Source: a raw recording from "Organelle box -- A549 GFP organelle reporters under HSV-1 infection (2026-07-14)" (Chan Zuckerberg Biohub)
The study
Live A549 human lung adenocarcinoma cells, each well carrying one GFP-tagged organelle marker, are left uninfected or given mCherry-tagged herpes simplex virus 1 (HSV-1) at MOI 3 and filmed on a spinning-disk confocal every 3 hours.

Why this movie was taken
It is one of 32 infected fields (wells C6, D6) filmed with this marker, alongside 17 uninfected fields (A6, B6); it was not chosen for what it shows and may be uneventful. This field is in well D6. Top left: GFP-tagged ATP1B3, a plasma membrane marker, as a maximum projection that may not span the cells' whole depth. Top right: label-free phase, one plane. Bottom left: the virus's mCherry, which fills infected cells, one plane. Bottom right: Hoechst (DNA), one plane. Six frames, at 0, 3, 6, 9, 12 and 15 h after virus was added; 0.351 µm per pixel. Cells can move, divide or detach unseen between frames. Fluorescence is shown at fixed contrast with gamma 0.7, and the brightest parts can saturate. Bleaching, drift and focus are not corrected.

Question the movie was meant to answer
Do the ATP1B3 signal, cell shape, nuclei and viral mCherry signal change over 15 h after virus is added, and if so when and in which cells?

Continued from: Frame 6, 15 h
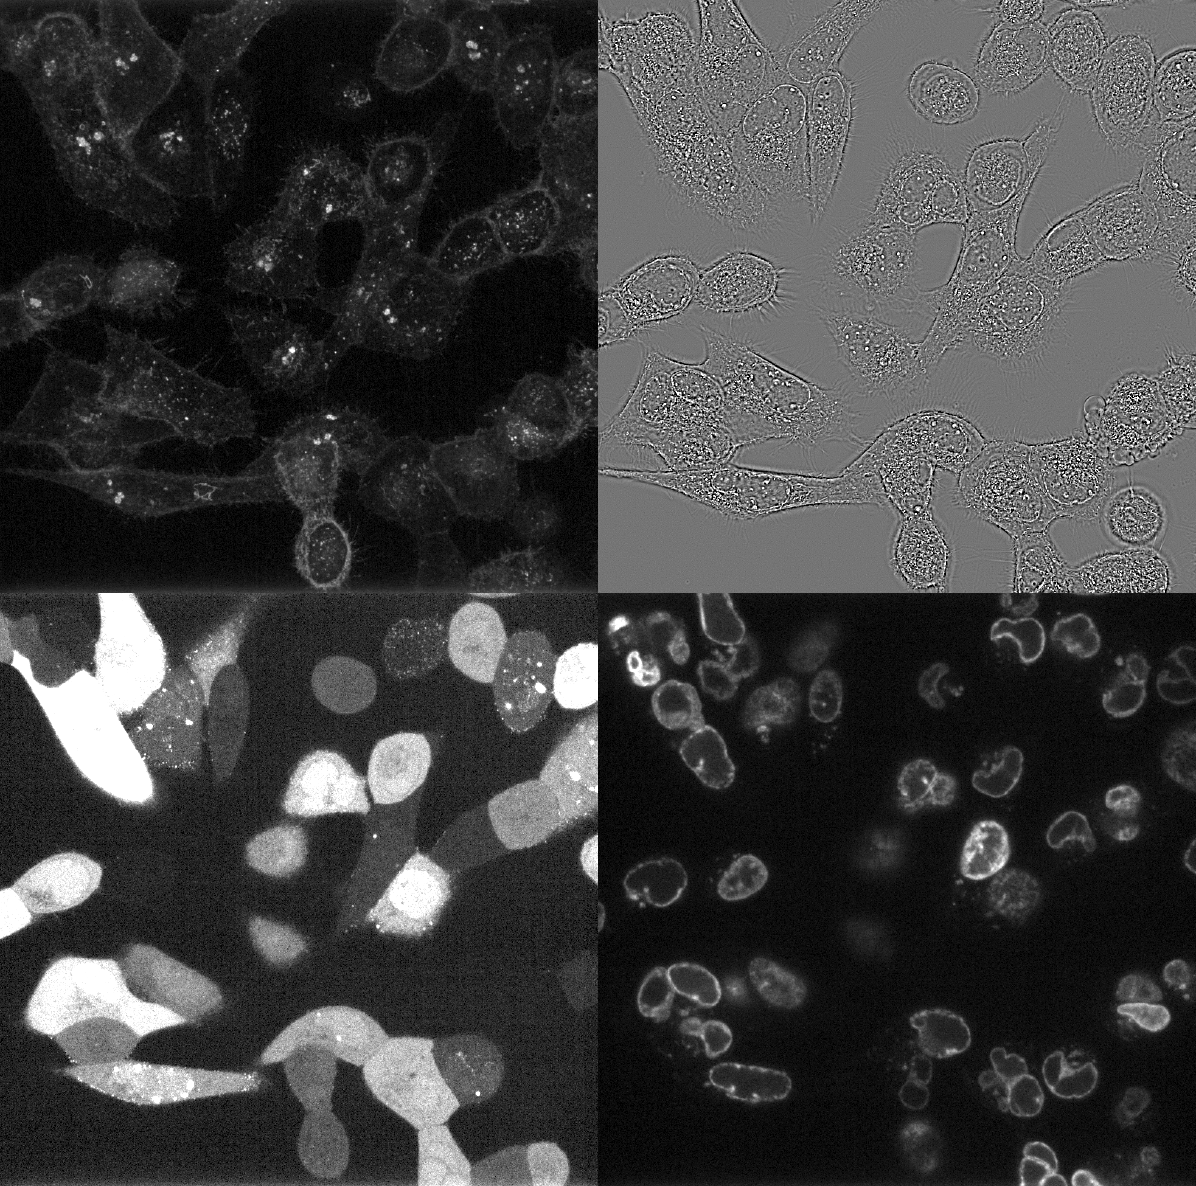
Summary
HSV-1 turns these A549 nuclei into viral factories, and individual cells pass through that program at different times. At 0 h the cells formed a largely joined sheet, with ATP1B3 on borders, free edges and puncta. By 3 h new gaps, spiky edges and three blebbing cells had appeared, before any detectable mCherry. Reporter emerged in about seven cells at 6 h, more than a dozen at 9 h, about thirty at 12 h and more than thirty-five at 15 h, probably mostly through delayed first-round expression. From 6 h, host chromatin withdrew to nuclear rims and clumps, as expected if replication compartments were expanding [PMC6832731]. By 9 h the sheet had broken into strands and compact cells, and diffuse ATP1B3 had halved; it reached about 30% by 15 h, while juxtanuclear clusters stood out from 12 h. Reduced synthesis or altered trafficking could explain this; HSV-1 is known to remodel the cell surface, partly by degrading the trafficking factor GOPC [PMC7539533]. At 15 h most cells remained attached, without wholesale lysis.

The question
All four readouts change. Viral mCherry rises from 6 h, and chromatin margination appears from 6 h and is widespread in mCherry-positive cells by 9 to 15 h. Cells separate increasingly from 6 h, while three uninfected fields from A6 and B6 close their gaps, so the retraction is associated with infection; the 3 h changes alone are ambiguous. ATP1B3 declines from 3 h, but only from 9 h is the loss over cell bodies clearly larger than in the uninfected fields, which keep about 70 to 90% of their signal at 9 h. Two other infected fields show the same decline, so bleaching cannot account for most of it. Neither retraction nor dimming follows reporter cell by cell: dark cells do both. Uninfected nuclei keep dispersed chromatin, and those fields show mitotic figures; none is caught in this field. Sampling every 3 h limits order and cell identity.

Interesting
1. Chromatin is already patchy or marginated when reporter is barely detectable (left-margin cell, 6 h; central latecomer, 12 h), and one lower-left nucleus is rimmed at 6 h with no detectable mCherry. Replication may precede reporter accumulation, or mCherry detection may lag. Confidence is moderate that they start close together and low that chromatin leads. Test with faster z-stacks, ICP8 staining and a viral polymerase inhibitor.

2. ATP1B3 shifts from many fine puncta toward fewer, larger juxtanuclear clusters by 12 to 15 h, while some cells gain mCherry bodies. Both could mark lysosomes or autophagosomes, but ATP1B3 could instead be held in the Golgi. Confidence is moderate for clustering and low for a shared compartment, since the panels use different optical sections. Test with LAMP1, LC3 and Golgi markers, plus surface labelling of ATP1B3.

3. Blebbing does not follow reporter. The upper cell blebs through 9 h, then is smooth, round and mCherry-positive at 12 h, so blebbing can resolve without immediate death. The right-margin cell blebs from 9 to 15 h and stays mCherry-dark. Uninfected fields contain blebbing cells too, so contraction or stress may suffice. Confidence is low from a few cells. Test with minute-scale imaging, ROCK inhibition, a caspase reporter and ICP4 staining.

